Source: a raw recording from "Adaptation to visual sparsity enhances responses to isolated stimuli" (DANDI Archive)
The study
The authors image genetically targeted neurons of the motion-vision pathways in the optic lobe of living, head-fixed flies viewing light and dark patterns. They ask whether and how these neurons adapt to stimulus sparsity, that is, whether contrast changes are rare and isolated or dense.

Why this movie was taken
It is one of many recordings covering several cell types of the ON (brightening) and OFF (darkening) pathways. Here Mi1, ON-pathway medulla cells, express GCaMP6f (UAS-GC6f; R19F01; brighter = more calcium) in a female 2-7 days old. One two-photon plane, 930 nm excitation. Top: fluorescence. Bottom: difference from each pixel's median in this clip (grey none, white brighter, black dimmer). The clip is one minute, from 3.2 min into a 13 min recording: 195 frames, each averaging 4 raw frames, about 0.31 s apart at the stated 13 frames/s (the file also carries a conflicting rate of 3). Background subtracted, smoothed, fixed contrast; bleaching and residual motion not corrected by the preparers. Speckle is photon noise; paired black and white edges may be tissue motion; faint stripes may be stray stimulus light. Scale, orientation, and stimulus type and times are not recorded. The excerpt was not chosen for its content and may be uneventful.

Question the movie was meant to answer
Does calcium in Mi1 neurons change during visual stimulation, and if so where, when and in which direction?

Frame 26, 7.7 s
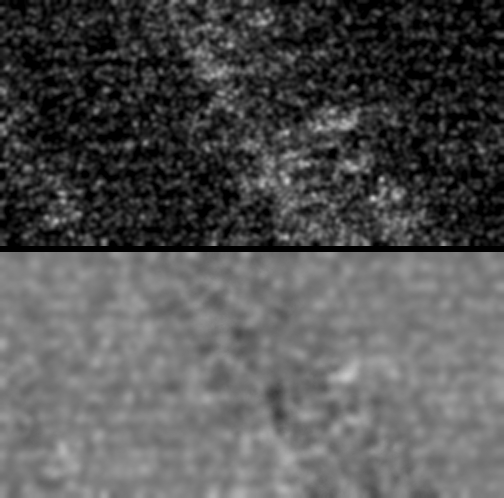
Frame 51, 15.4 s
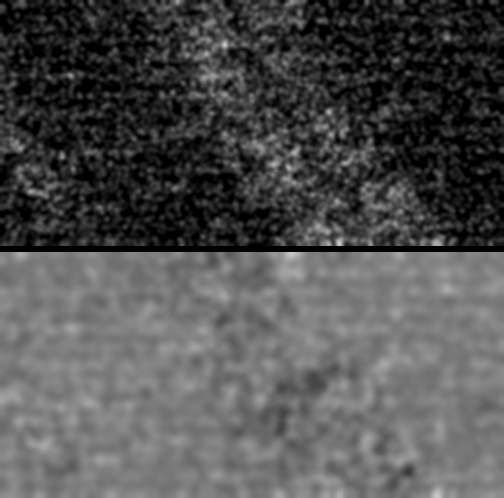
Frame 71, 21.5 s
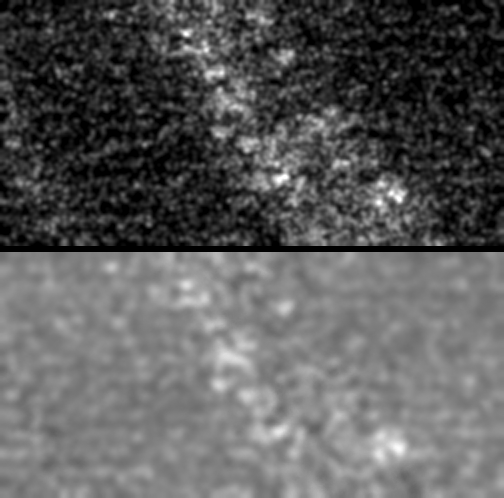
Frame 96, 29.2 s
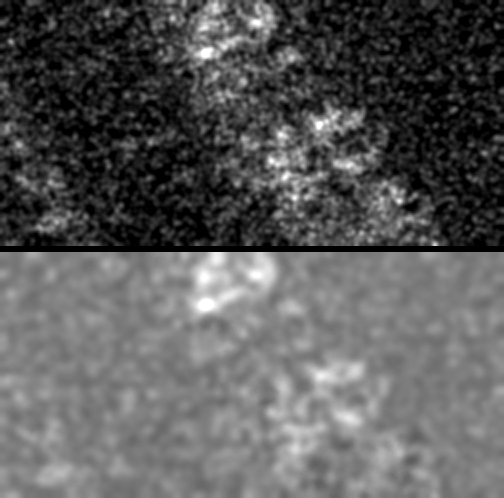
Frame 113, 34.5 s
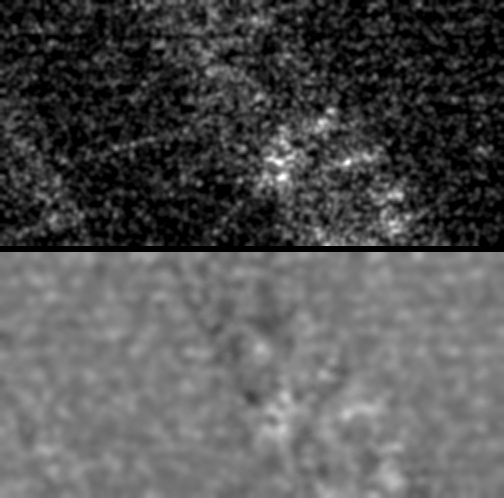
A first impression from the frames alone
One Mi1 column flares repeatedly in the same place, often while its neighbours are quiet. Seen: the same compact site is above its median at 4.6-4.9 s, weakly at 8.3, 21.5 and 25.5 s, at 30.8 s, strongest at 44.6 s (more than three times median by the notes), and its area flares at 48.3 s. Several flares have neighbours near or below median, and most decay over several frames. Inference: this Mi1 cell is a calcium hot spot, either because a local light change repeatedly reaches its receptive field or because it is intrinsically active. The intervals are irregular (about 4 to 17 s), so there is no simple clock. If spontaneous, it would be noise in the ON pathway that T4 must tolerate. If sparse light drives it, it is the isolated event the study asks about.

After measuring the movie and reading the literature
One medulla column flares, sometimes alone; cause untested
One spot in a fly's visual brain really does brighten nine times in a minute, three of them while the rest of the band is quiet, but it is the outer end of a column-shaped unit like those beside it; ordinary responses to local light changes are the simplest, untested, explanation.

Cause comes first because it cannot be tested here: there is no stimulus log, darkness recording or red marker, so whether light or the cell itself starts these flares is open.

Mi1 cells are repeated once per column across the fly medulla, each looking at a small part of the scene. The site at the outer edge of the labelled band brightens in nine runs during the minute, five of them among the reader's seven times. The largest is at least threefold, clipped by the display. Those listed at 8.3 and 25.5 s are within ordinary fluctuation. Only one of nine decays over several frames.

Whole-field movement does not explain the rises: shifts are small, and displacing the static image by up to 8 pixels cannot approach the flare. Background in the same rows hardly changes. Averaging, smoothing and subtraction could not create a localised repeated peak, though averaging hides timing.

'Often while its neighbours are quiet' must shrink. Outside the site and its strip, the band was quiet in three of nine runs (15-16, 87, 158-159) and raised in six, including the strongest.

The 'compact hot spot' is better described as the bright outer end of an elongated unit. The near inner strip shares its time course (r = 0.70; 0.49 without the largest flares; both above every circular shift). Run by run, support is weaker: the near strip is clearly active in four of nine, the far strip in two, and the far correlation is insecure outside the large flares. At 15-16 the rise looks nearly confined to the outer arbor. Elsewhere in the same movie the pattern is general: 32 of 33 testable, overlapping seeds correlate more along the column axis than across it, with one compact exception in the seed maps. I infer, from anatomy, one column's outer and inner arbors.

The site is not special: it leads a patch comparison for isolated events but was picked for that, and is no outlier on a noise-scaled test. It responds weakly to the late band-wide flashes, which fits either a different receptive field or private activity. Activity regimes resembling changing stimuli make local light the simplest cause (about 75%); spontaneous activity (about 13%) and arbor-confined calcium (about 7%) remain.

None of four other movies showed an equivalent. Localised Mi1 responses are established (PMC13211874, opened), and the source abstract concerns isolated stimuli, though the full paper was not found. What is left as new is only a description of this clip. Aligning the 13-minute trace to the stimulus log would settle the cause.

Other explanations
(1) Intrinsic or spontaneous activity of one Mi1 cell, about 13%. For: runs 15-16, 87 and 158-159 occur with the rest of the band below median, and the site responds weakly to the late band-wide flashes. Against: nothing requires it, and 6 of 9 runs occur when the band is raised. Needed test, not possible here: darkness or stimulus log.

(2) Calcium confined to the outer arbor (compartmental), about 7%. For: 5 of 9 runs lack clear near-strip co-activation, 15-16 among them. Against: those runs are the weaker ones, where a dimmer inner arbor could miss detection; the strongest three runs (101-102, 145-150, 158-159) co-activate.

(3) Movement or focus, about 3%. Against: a check. Local z movement is not strictly excluded without a red marker.

(4) Noise or stray light, about 2% for the five main events; adequate for the claimed events at 8.3 and 25.5 s and possible for the weakest run, frame 97.

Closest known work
Nearest, opened: PMC13211874. GCaMP6f in Mi1, single-cell ROIs, transient-then-sustained rise to full-field light, localised receptive field with fast ON and slow OFF subfields (width about 16 degrees). Same: cell, indicator, local cell-by-cell responses. Different: averaged filters with known stimuli. Left as new: only the description of nine runs in one unlabelled clip; no new principle.

Opened: PMC6823504, Mi1 voltage and glutamate by ROI at about 13 Hz; full-field stimuli, not calcium. Opened: PMC7485980, serotonin effects on optic-lobe neurons; the passages read report no spontaneous Mi1 flares.

Not opened (search result only): PMC8371135, PMC5435463, PMC11450186, circuit background. One search for spontaneous optic-lobe calcium activity found no matching report, which is weak evidence given the search reaches only open papers.

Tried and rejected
Whole-field movement (rejected with injected-shift control; a first registration in a check crashed and was replaced). Stray light or scan stripes as a stimulus read-out (stripes exist but do not track the site, r = -0.02, or the band, r = 0.13).

Uniqueness of the site: not supported. It leads 118 bright patches on isolated events at a fixed threshold, but it was chosen for flaring, and on a noise-scaled test it has 2 local events while other patches have up to 4. Far-inner co-activity outside the largest flares: not secure (p = 0.054). Seed (y220, x410) stayed compact, against the column pattern. A moving wave at 144-148: not claimable at 0.31 s per frame.

Could processing have made it? Averaging 4 frames cannot create a localised rise but hides sub-0.3 s timing. Smoothing and 2x enlargement blur across neighbours by a few pixels, not over the 40-100 px strip. The clip median and background subtraction are additive and nearly uniform, so they cannot make local peaks. Saturation flattens the 146 peak. The one-minute excerpt (of 13 min) limits the event count and makes irregular intervals uninformative.

Contours overlaid on the seed maps of a check are vertically flipped by a plotting error; maps and boxes are correct, and only those were used.

